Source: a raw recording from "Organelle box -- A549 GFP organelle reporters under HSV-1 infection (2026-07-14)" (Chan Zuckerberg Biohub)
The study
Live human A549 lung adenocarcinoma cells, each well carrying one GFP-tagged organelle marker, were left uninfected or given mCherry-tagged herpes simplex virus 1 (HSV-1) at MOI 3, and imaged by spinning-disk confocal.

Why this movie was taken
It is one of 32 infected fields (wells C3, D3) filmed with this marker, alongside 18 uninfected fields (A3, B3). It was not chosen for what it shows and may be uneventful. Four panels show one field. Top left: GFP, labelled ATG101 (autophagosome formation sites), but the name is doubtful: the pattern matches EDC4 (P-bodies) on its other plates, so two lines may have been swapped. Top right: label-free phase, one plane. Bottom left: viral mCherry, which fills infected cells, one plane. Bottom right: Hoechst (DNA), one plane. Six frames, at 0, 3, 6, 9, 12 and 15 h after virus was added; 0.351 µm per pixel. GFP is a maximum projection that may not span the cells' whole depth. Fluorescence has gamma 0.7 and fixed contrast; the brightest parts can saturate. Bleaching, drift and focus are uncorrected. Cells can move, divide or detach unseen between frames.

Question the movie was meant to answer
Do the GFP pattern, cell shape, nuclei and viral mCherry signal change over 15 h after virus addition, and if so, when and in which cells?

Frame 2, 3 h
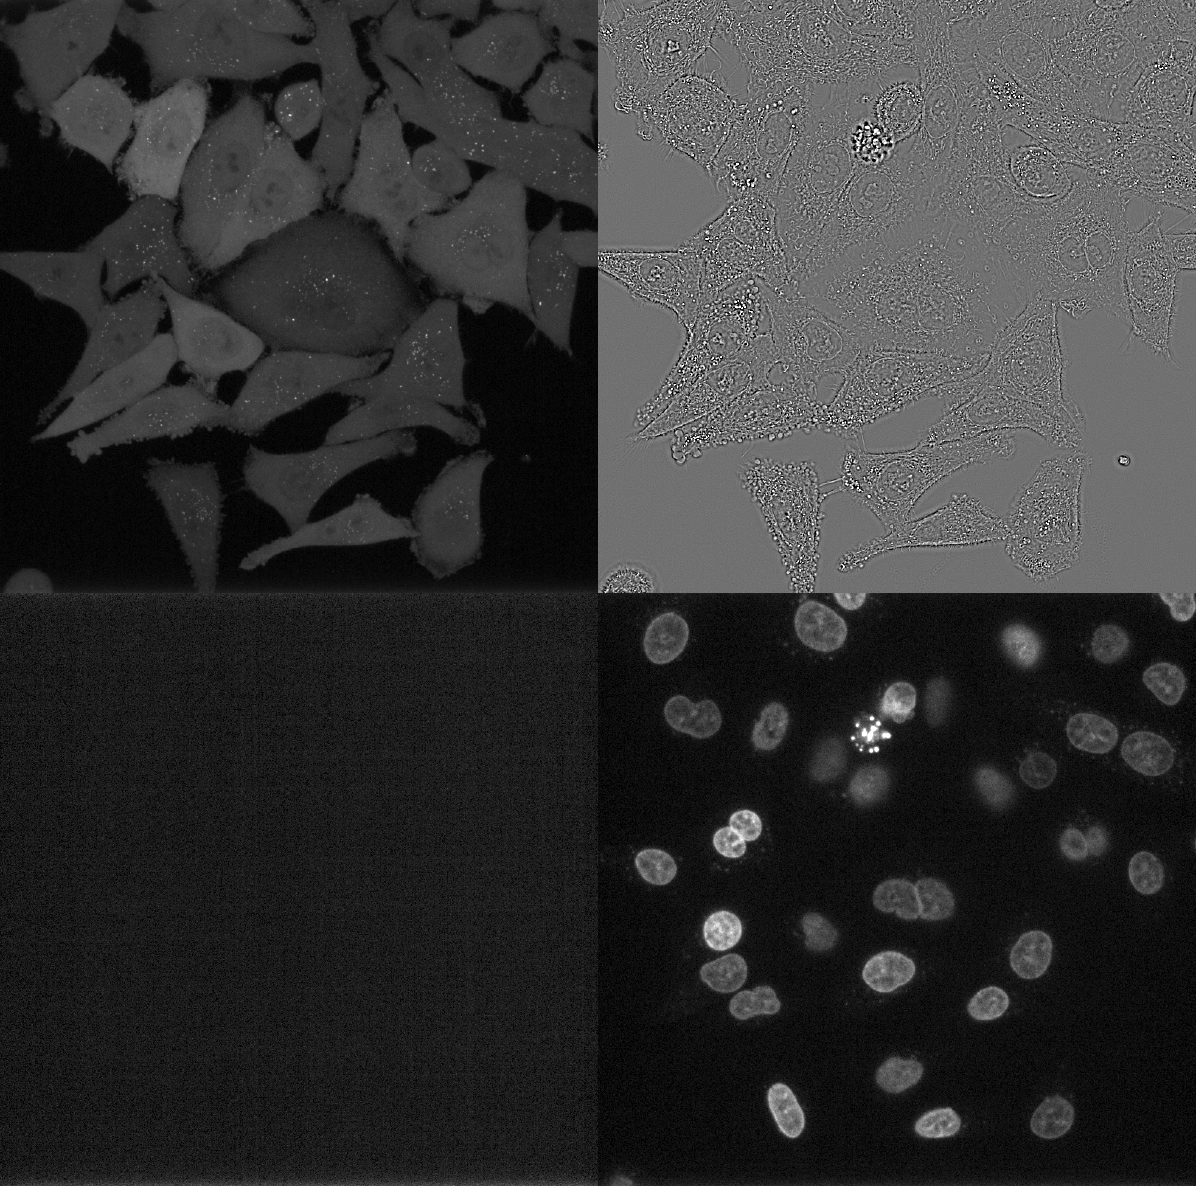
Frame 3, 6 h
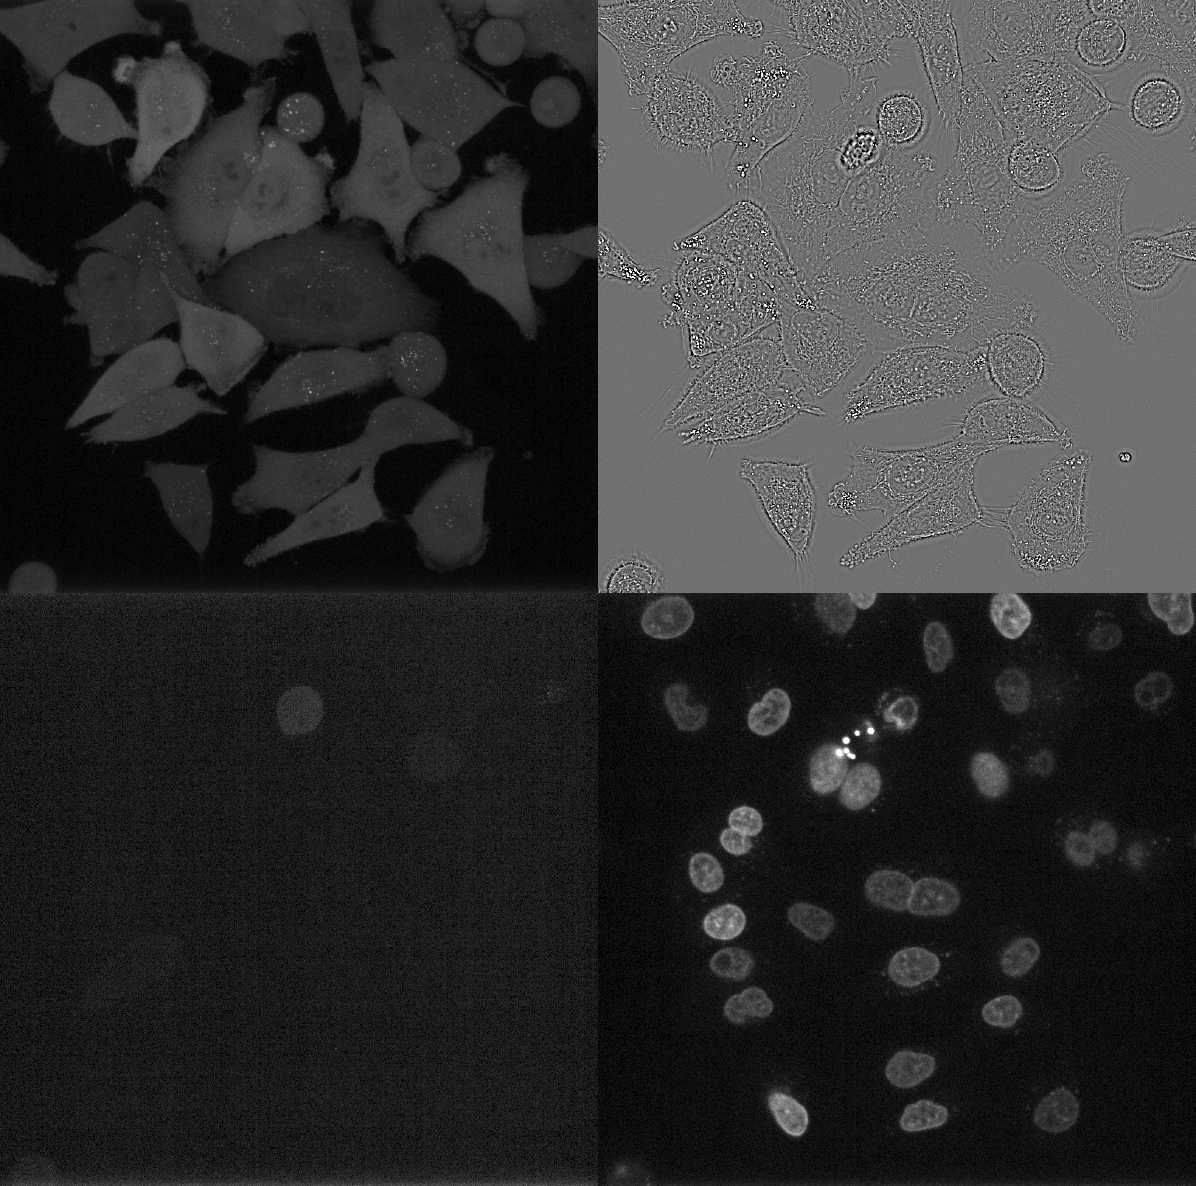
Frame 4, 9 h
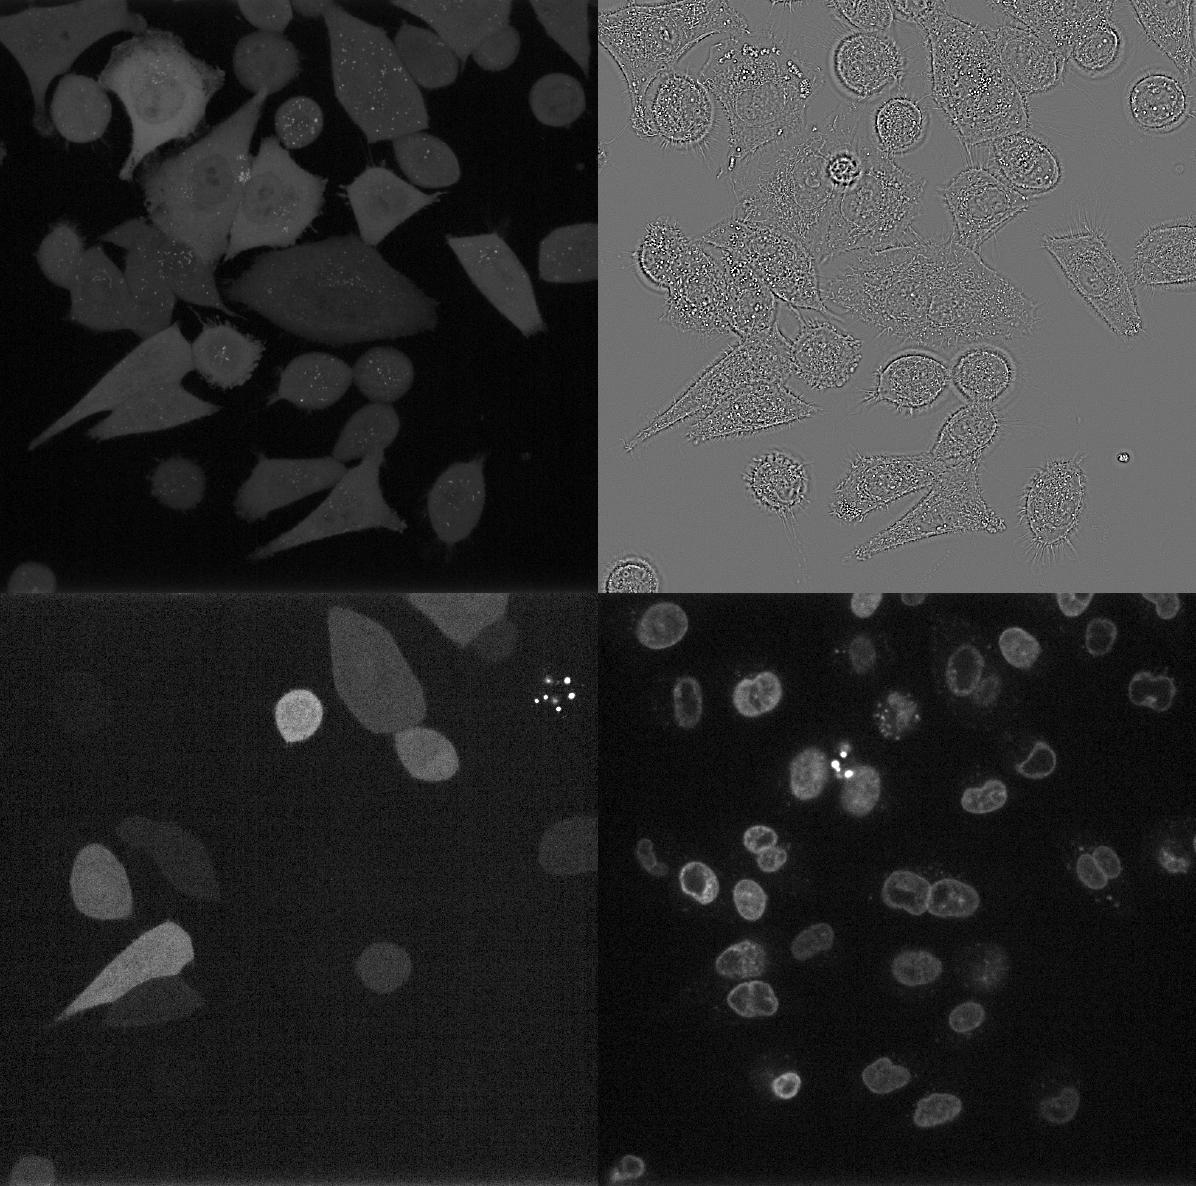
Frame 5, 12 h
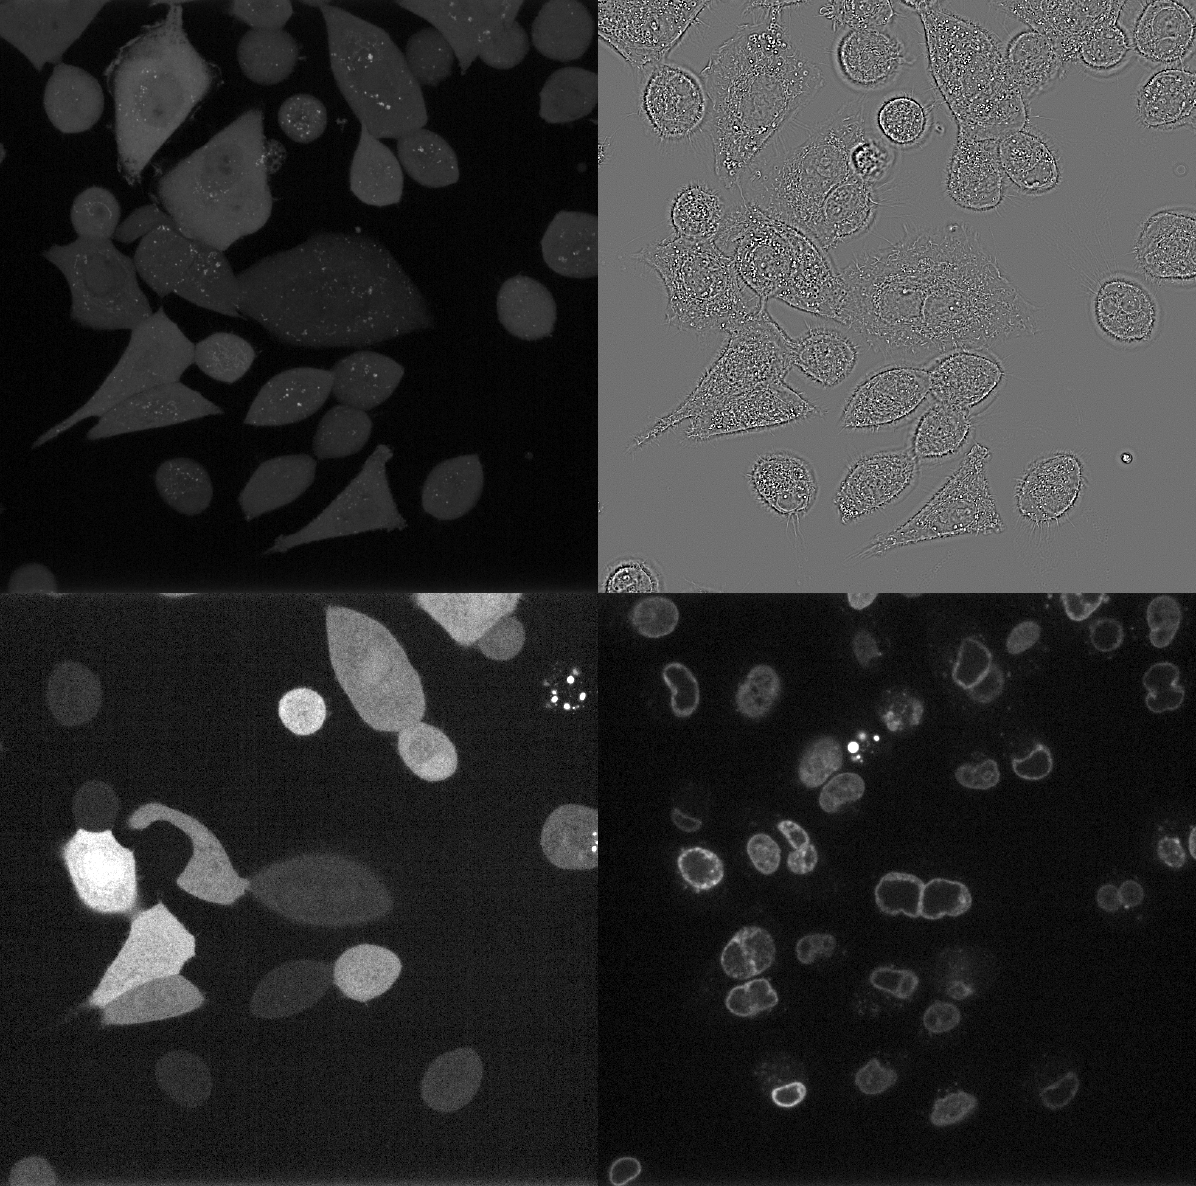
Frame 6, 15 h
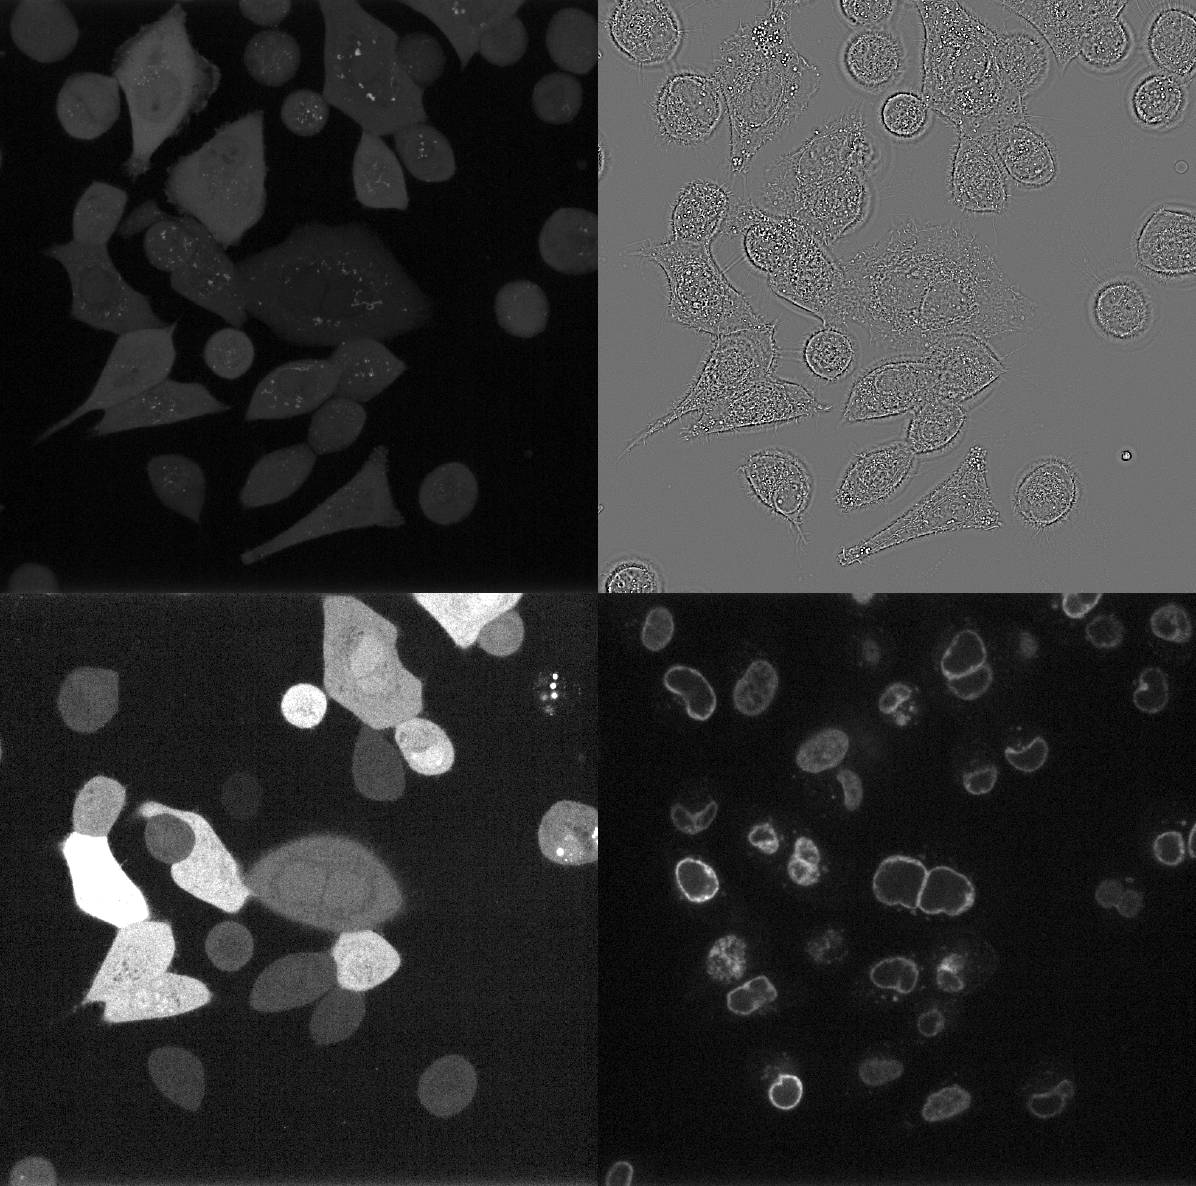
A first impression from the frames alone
Two nuclei in one cytoplasm remodel out of step, and before the reporter is detectable. Seen: at 9 h one nucleus is already partly hollow while mCherry is undetectable; by 12 h both have hollow centres with sharp rims and mCherry is faintly positive; at 15 h both are swollen. Known: HSV-1 replication compartments displace host chromatin. Inference: the nuclei may have received or activated genomes separately, with the second seeded or activated through shared cytoplasm. The very large cell volume would dilute the reporter, so its late appearance may not mean late viral gene expression. A binucleate cell is a natural test of whether infection timing is set per nucleus or per cytoplasm.

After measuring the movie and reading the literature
Paired nuclei both hollow out by 9 hours
In one large herpes-infected cell with two nuclei, both nuclei began to hollow out within the same 3-hour gap, one slightly ahead of the other in the single plane filmed, so the claimed order of events is not established.

Untestable here, and needed for the first reader's claim: a Hoechst z-stack, finer timing, a genome or early-protein label, total reporter per cell, and a sister-versus-neighbour comparison. None could be run. What follows concerns one pair of nuclei in one cell.

A large, flat A549 cell holds two abutting nuclei from the first frame, inside one GFP outline and later one mCherry outline. At 0-6 h neither nucleus has a DNA-poor interior (0-2%). At 9 h both do: 26% on the left, 17% on the right (holes of 36 and 22 µm²). At 12 h the values are 79% and 73%, at 15 h 78% and 79%. The left lead at 9 h survives four of five thresholds and reverses at the loosest. So the first reader saw a real but modest difference and missed a real hole in the right nucleus. Both nuclei have larger areas at 15 h.

Viral mCherry looks absent at 9 h, but averaging gives 3.7-5.5 (x10^-3) in the cell against cell-free patches with SD 0.96 and maximum 2.1, and nothing at 6 h. Against this, GFP-bright regions without visible mCherry reach 2.7. Signal at 9 h is probable, not certain, so whether chromatin clears before the reporter is unresolved.

Could the data handling produce this? Hoechst and mCherry are single planes, not projections, so the 36 versus 22 µm² difference may be where the slice falls. The movie is 8-bit, resized, gamma-coded and black-clipped, and mCherry bleeding from bright neighbours was not modelled; this could alter or create a signal as faint as that at 9 h. It could not create the near-complete clearing at 12-15 h. Sampling at 3 h hides any shorter offset.

Elsewhere, hollow and mCherry-positive nuclei rise in 3 of 3 infected movies, with no trend in 2 of 2 controls. At 9 h in the main field 5 of 31 nuclei were scored hollow but mCherry-negative and 3 the reverse. Of six other pairs or clusters, two are confounded by focus, one looks unequal but is of uncertain identity, one stays intact, one pair is cleared in both by 9 h, and a four-nucleus cell is uneven at 6 h. Neither synchrony nor asynchrony is a repeatable finding here.

Chromatin displacement with growing replication compartments and later nuclear enlargement is published (PMC6832731), as are between-cell onset differences of over 3 h (PMC5671993). I found no report on sister-nucleus timing, but one cell does not supply one. Separate seeding or activation per nucleus remains an untested inference.

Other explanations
1. Separate delivery or activation of genomes in each nucleus. For: left lead at most thresholds; uneven four-nucleus cell at 6 h. Against: both cleared within one interval. Not tested (no genome label). About 15%. Seeding of the second nucleus by progeny from the first: the right hole faces its sister, but one 3 h interval leaves little time; under 3%.
2. Pure single-plane sampling with equal 3D compartments: other pairs change apparent state with focus; against, both rims look equally sharp here. About 40%, included within the best explanation.
3. Reporter dilution in a large cell: not testable, as mCherry is one confocal plane and neither volume nor total reporter is available. A delayed start explains the course equally well.
4. Chromatin clearing truly precedes reporter production: not excluded. The 9 h signal is small, and 5 of 31 nuclei at 9 h were scored hollow and mCherry-negative, but that score also flags 0-4 nuclei per frame in uninfected or pre-reporter frames.
5. Nucleolus or focus change: no holes at 0-6 h, full clearing at 12-15 h; under 2%.
6. Two overlapping cells: single GFP and mCherry outline around both nuclei; under 3%.

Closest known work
Nearest, opened: PMC6832731 (passages): HSV-1 compartments expand while host chromatin is displaced to the rim, concurrently; Vero nuclear volume 600 µm³ at 8 h and 1030 at 12 h (uninfected 690). Same: hollowing and enlargement on the same timescale. Differs: no sister nuclei in the passages read.
PMC5671993 (passages opened): HSV-1 mCherry reporter onset varies by more than 3 h between cells; synchronising nuclear genome entry did not improve synchrony. Differs: between cells, not between nuclei of one cell.
PMC7948757 (passages opened): several infection stages coexist at each time at MOI 3; cites chromatin displacement. Differs: no sister-nucleus comparison in the passages read.
Abstracts only: PMC5378911, PMC5473834, PMC12818678 (marginalised chromatin, enlarged compartment); PMC13486072 (sister nuclei of binucleate cells used to split variability, for DNA damage, not virus).
Left as new: only the anecdote that two sister nuclei cleared in the same 3 h interval in one cell. Searches gave no direct match, but older work on herpes syncytia may lie outside them.

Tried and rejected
Automatic hollow/mCherry calls: useful for trend, but they flag 0-2 nuclei per frame in controls and up to 4 at 0-3 h in infected fields (nucleoli, focus), so reporter-negative hollow counts are unreliable cell by cell. Automatic search for touching nuclei: merges or drops most pairs and includes neighbouring cells, so no sister-versus-stranger statistic was made. My first draft said seven other groups were viewed; the count is six. Viewed by eye: top pair of the main field and the field_C_3_2 pair, unequal mainly with one nucleus out of focus; a small main-field pair at x~160, y~240 (0.34 vs 0.00 at 9 h), unequal in focus but cell identity unsure and already mCherry-positive; a right-edge pair intact in both; a four-nucleus cell in field_C_3_4, uneven at 6 h and all cleared to differing degrees by 9 h; a pair there cleared in both by 9 h. A left/right readout at 6 h in a check was discarded because both seeds hit the same nucleus; a check is used.

